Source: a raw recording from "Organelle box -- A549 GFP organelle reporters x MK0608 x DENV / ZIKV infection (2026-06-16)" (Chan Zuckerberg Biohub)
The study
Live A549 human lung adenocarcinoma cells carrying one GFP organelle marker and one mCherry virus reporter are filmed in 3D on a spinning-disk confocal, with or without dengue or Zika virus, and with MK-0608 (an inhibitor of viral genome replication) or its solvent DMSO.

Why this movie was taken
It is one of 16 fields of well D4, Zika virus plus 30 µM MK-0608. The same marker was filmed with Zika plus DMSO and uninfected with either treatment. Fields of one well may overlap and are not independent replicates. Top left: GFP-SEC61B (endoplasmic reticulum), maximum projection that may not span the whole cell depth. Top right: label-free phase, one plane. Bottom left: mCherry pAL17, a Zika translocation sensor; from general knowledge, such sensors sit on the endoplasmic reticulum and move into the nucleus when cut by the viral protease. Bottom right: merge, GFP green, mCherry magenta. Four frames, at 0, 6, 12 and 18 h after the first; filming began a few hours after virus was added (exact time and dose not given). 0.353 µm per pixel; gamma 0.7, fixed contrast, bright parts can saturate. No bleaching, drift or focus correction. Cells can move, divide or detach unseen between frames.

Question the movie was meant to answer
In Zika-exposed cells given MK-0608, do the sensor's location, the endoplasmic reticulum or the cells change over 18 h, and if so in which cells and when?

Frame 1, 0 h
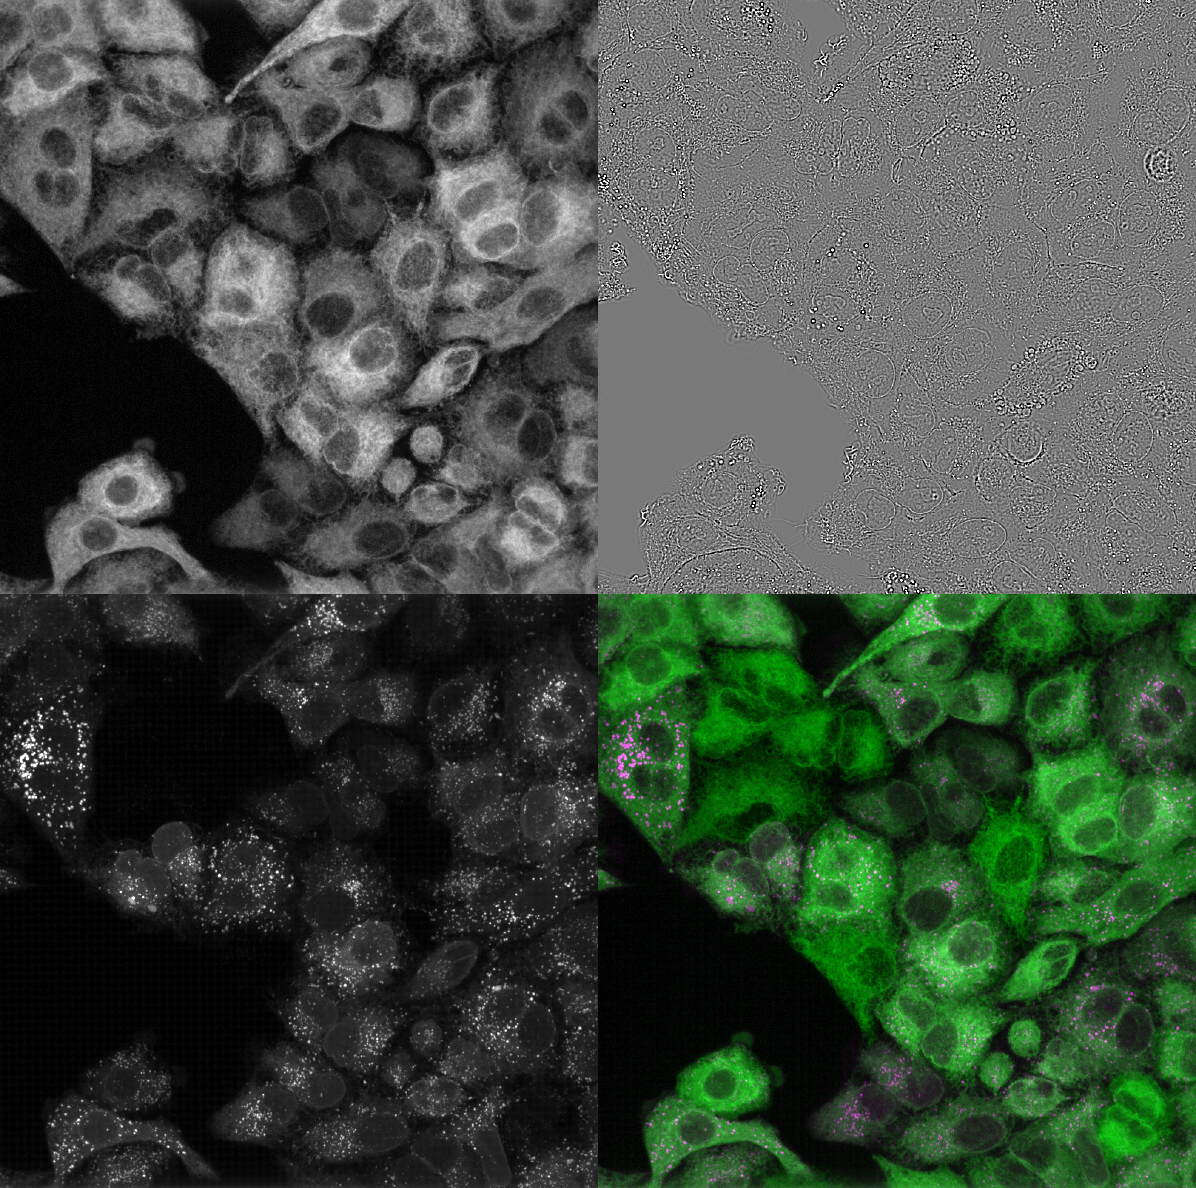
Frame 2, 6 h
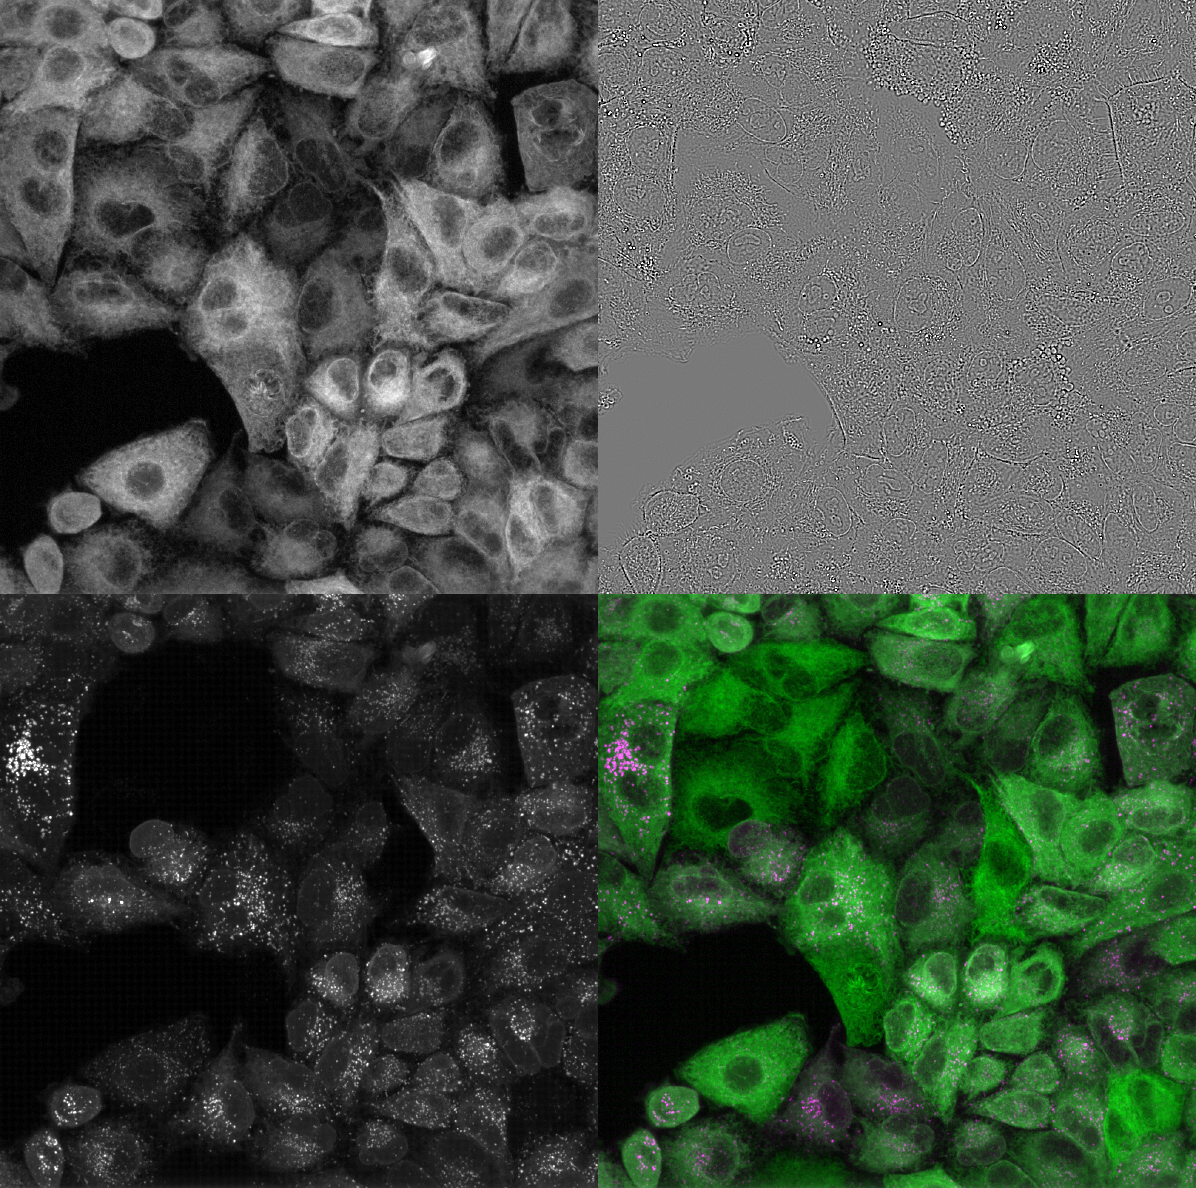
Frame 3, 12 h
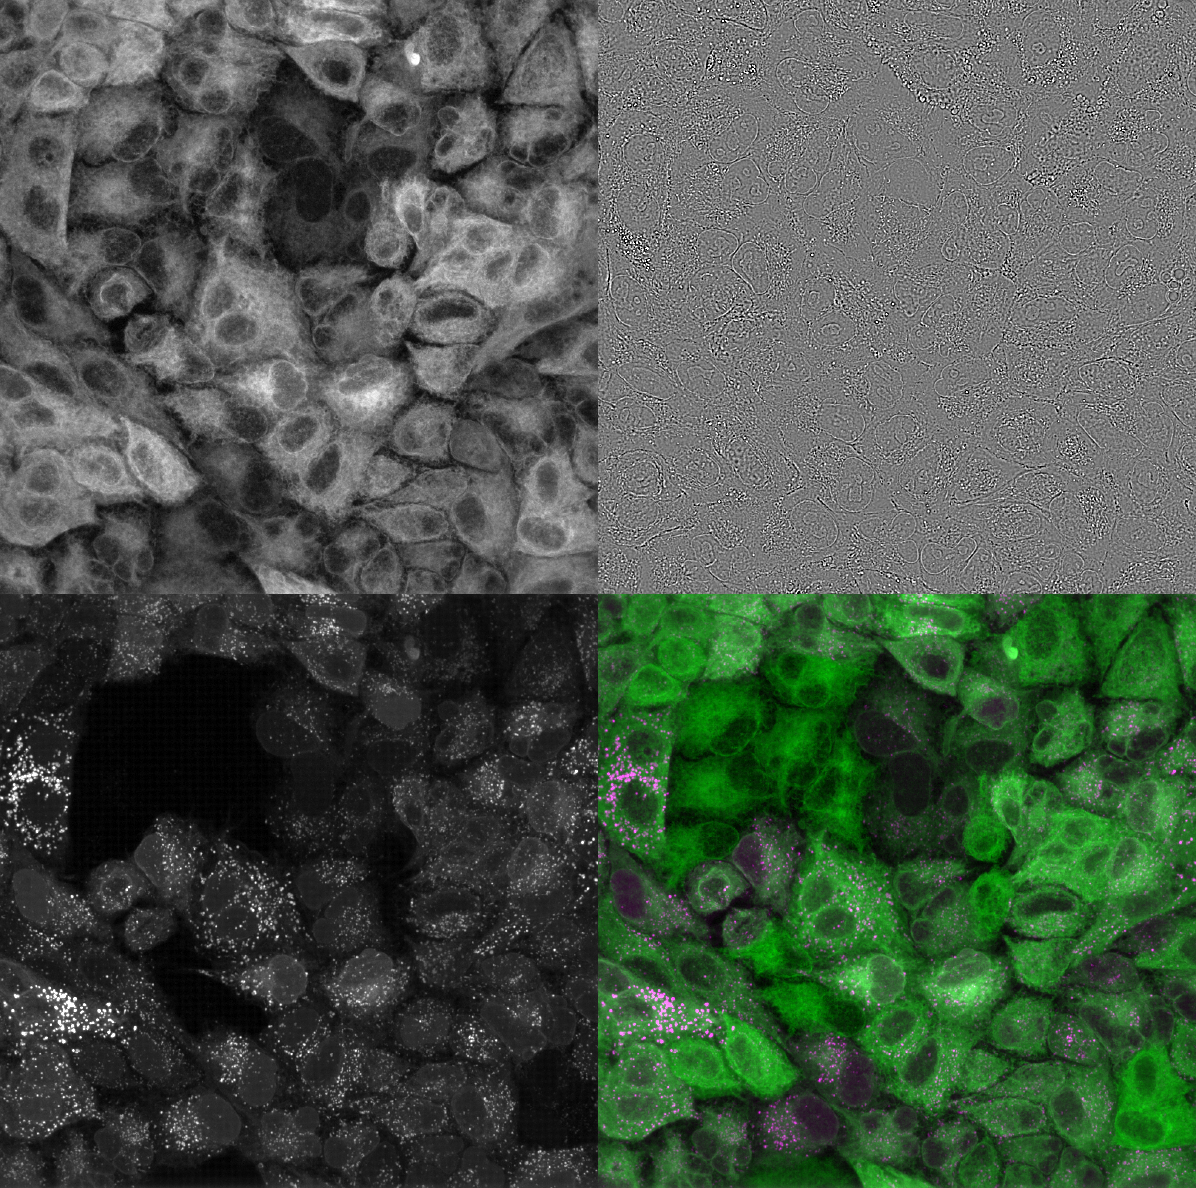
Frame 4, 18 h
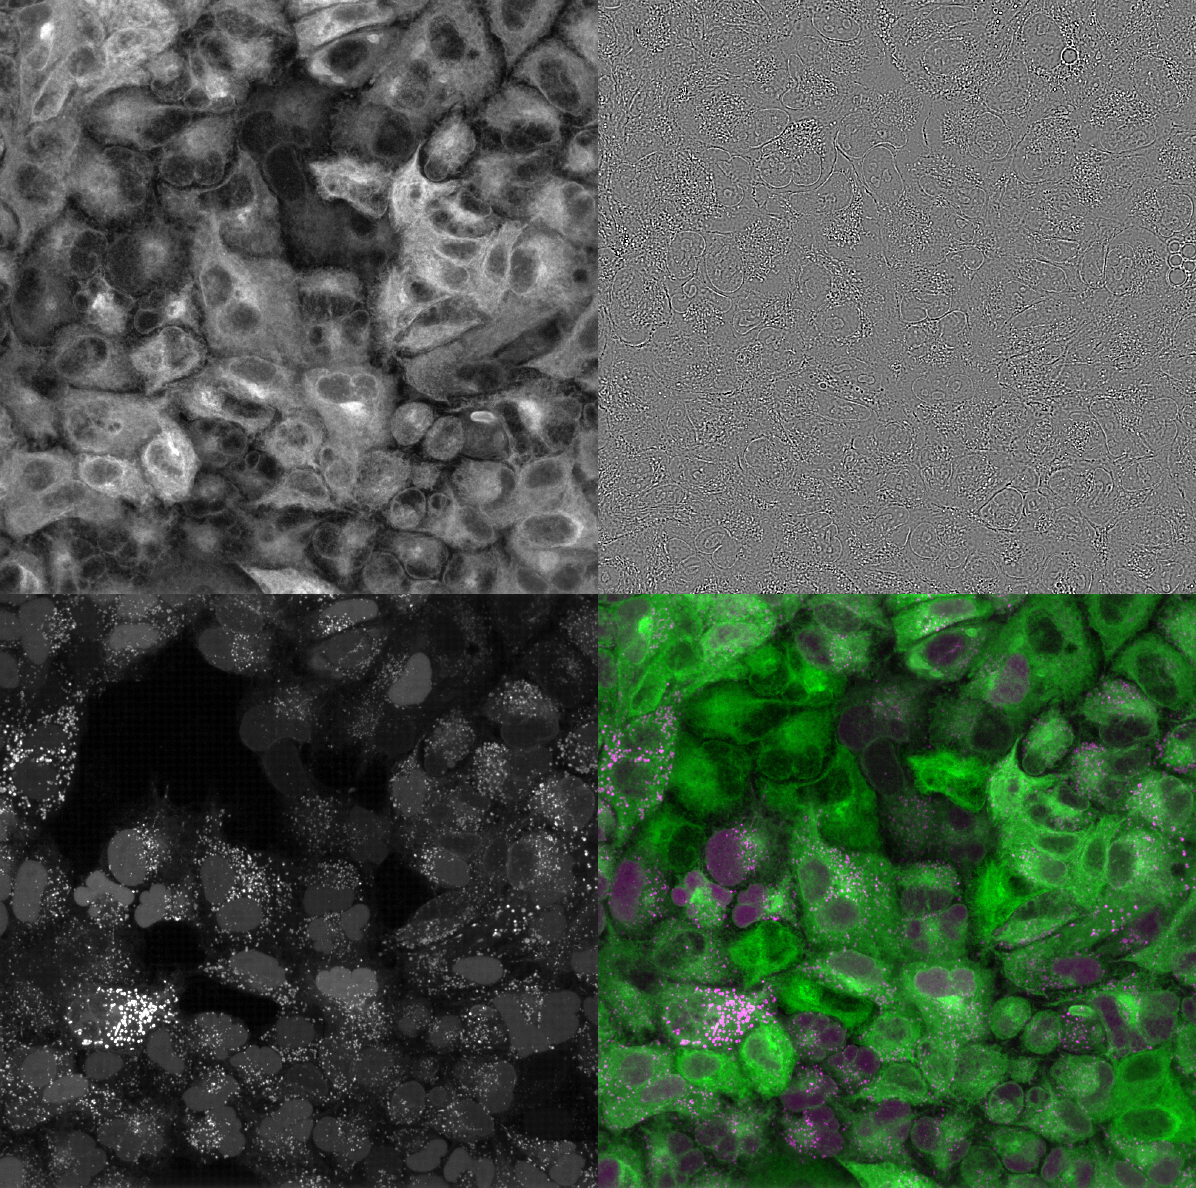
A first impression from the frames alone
Sensor-filled, multilobed nuclei surround compact ER where two rounded cells sat 6 h earlier. Frames: at 12 h two small round cells sit here, one with SEC61B ringing a dark centre and one with a dark slit. At 18 h this place holds clusters of smooth sensor-filled lobes around bright, compact SEC61B. Another cell to the right also seems to have several small sensor-filled lobes. Knowledge: flaviviruses build membrane beside the nucleus and can indent it, and failed chromosome segregation also gives lobed nuclei or micronuclei. Inference: infection may have overlapped with mitosis, so the envelope reformed around an ER mass, or growing ER may have pressed on an interphase nucleus. These predict different timing. Some uninfected nuclei are also lobed, so only the combination of lobes, central ER and released sensor is unusual.

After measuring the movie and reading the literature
Lobed, sensor-filled nuclei beside dense membrane in Zika-exposed cells
In four of four Zika-exposed fields, and in neither of two uninfected ones, some cells end up with a lobed nucleus filled with an infection sensor beside a dense clump of internal membrane, so the two cells pointed out here are examples of a common change rather than a special event.

What could not be tested comes first: there is no chromatin, lamin or viral marker, no time point within the 6 h gaps, no z-stack and no replicate well. Cause and mechanism therefore stay open.

The observation holds for both cells of the pair. One elongated sensor-positive cell occupies the place at 6 h, two small touching cells at 12 h, and at 18 h two clusters of smooth lobes beside dense SEC61B. mCherry at the measured nuclear spots rises from 0.07 to 0.19-0.24 in linearised units, and ER cores are about three times the field median without saturating. SEC61B rims and single-plane phase contours trace the lobes, so projection alone is unlikely to have made them; it could hide whether lobes are joined in depth. That the two are daughters of one division is inferred.

The pair is not a special event. Lobed, sensor-filled nuclei beside compact ER appear in 4 of 4 Zika fields and in 0 of 2 uninfected fields, which cannot release the sensor. Compact ER blobs at 18 h number 94 in the vehicle Zika field, 58, 44 and 64 with MK-0608, and 21 and 14 uninfected. Nuclei with three or more lobes, counted once and only semi-blind, number 15 in the vehicle Zika field; 7, 3 and 9 with drug; 4 and 2 uninfected. Thus an excess of lobing is clear only in the one vehicle field, and one drug-treated field does not exceed an uninfected one.

Does ER shape the nucleus? The link is loose: 54 of 65 low-solidity objects had bright ER beside them, but so did 42 of 65 rounder ones. An ER mass is not enough. For the reader's two routes, one nucleus in the main movie goes from oval, slightly bumpy, at 12 h to three-lobed at 18 h with no division seen, which suggests that mitosis is not always needed. For the reported pair a recent division is likely and may have contributed. Six-hour sampling cannot decide.

The parts are known. Zika converges ER into perinuclear main replication compartments (PMC10754076), makes dense Sec61beta-positive central ER (PMC7708840), and cut ER-anchored reporters enter the nucleus in dengue infection (PMC9640912). Zika also disturbs mitosis in neural progenitors (PMC5180086). The lobing I did not find in print, after a limited search. The record has no paper. Filming every 5-10 min with chromatin and lamin markers, plus blinded counts across wells, would settle the route.

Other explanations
1. Mitotic origin: envelope reformed around ER, or chromosome missegregation, in an infected cell. About 40% as a contributor for this pair, 20% as the general cause. For: one cell at 6 h, two small rounded neighbours at 12 h; Zika causes micronuclei and lagging chromosomes in neural progenitors (PMC5180086); a rounded mitotic-looking cell in D4_9 at 6 h is followed by ER-rich neighbours, one of which looks lobed at 18 h. Against: 1 nucleus in the main movie, (350,385), is large, oval and slightly bumpy at 12 h and three-lobed at 18 h with no division seen; identity is by position and an unseen division is possible. n = 1, so this does not exclude the rival.
2. Baseline A549 lobing plus independent infection (about 20%). For: 4 and 2 lobed nuclei uninfected, 3 in D4_12; ER masses also sit beside round nuclei. Against: 15 in Zika+DMSO; two neighbouring cells both strongly lobed.
3. Apoptotic fragmentation (about 5%). Against: lobes are large, smooth and sensor-retaining, with phase contours intact. No death marker.
4. Overlapping cells or projection (about 5-10% for the pair). Against: sensor, SEC61B rims and single-plane phase agree. Whether lobes are joined or separate nuclei in depth is not known.
5. MK-0608 as cause (under 5%). Against: most frequent without drug; 2 lobed nuclei in B4_2.

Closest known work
Nearest opened: PMC10754076 (passages). Zika replication compartments are ER clusters that grow, merge and converge at the nucleus in live cells. Same: compact perinuclear ER. Differs: no nuclear lobing in the passages returned. Left as new: only the accompanying lobed nuclei, and only as far as this limited search goes.
PMC7708840 (passages): dense crescent-shaped central ER with Sec61beta-GFP and dsRNA in Zika-infected U87; fixed cells; no lobing in passages.
PMC9640912 (passages): ER-anchored reporter cut by flavivirus protease enters the nucleus from about 8 h in dengue while ER signal rises. Same sensor logic.
PMC13288479 (abstract; passages): Zika replication vesicles cluster on one side of the nucleus in A549. No nuclear-shape match.
PMC5180086 (passages): Zika mitotic errors and micronuclei in neural progenitors; bears on rival 1.
PMC11647624 (abstract only): perinuclear vimentin induces lobulated cancer nuclei. PMC12968617 (abstract only): Zika and dengue form a vimentin cage. A possible mechanism, untested here.
PMC13517270: shape terms gave no match. PMC8435300, PMC6971992 (passages): viral factories near the nucleus, no lobing. From memory, not opened: Cortese et al. 2017, cytoskeletal cages around Zika factories, may show indented nuclei.

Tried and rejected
Solidity of sensor-filled nuclei: low-solidity objects with bright ER 10 of 27, 6 of 23, 15 of 34 in Zika+MK-0608 (main, D4_12, D4_9) and 23 of 46 in Zika+DMSO; 1 of 4 and 1 of 2 uninfected. Not evidence on lobing between conditions: it only finds sensor-filled nuclei, merges neighbours and cuts outlines; reported because it shows round nuclei with bright ER are nearly as frequent (8, 6, 14, 14).
Raw sensor-area thresholds rise in uninfected fields too, so they track confluence and cytoplasmic signal, not release.
Early ER-blob counts are inflated by gaps (uninfected 43 and 44 at 0 h), so only 18 h is compared.
My earlier reading that sensor-negative cells in C4_3 rule out the reporter as cause is withdrawn: without a nuclear signal, the bright-rimmed lobes there at 18 h may be vacuoles.
Lobe counts are one observer, once, on fields already seen, without total cell numbers, and did not require ER beside the nucleus.

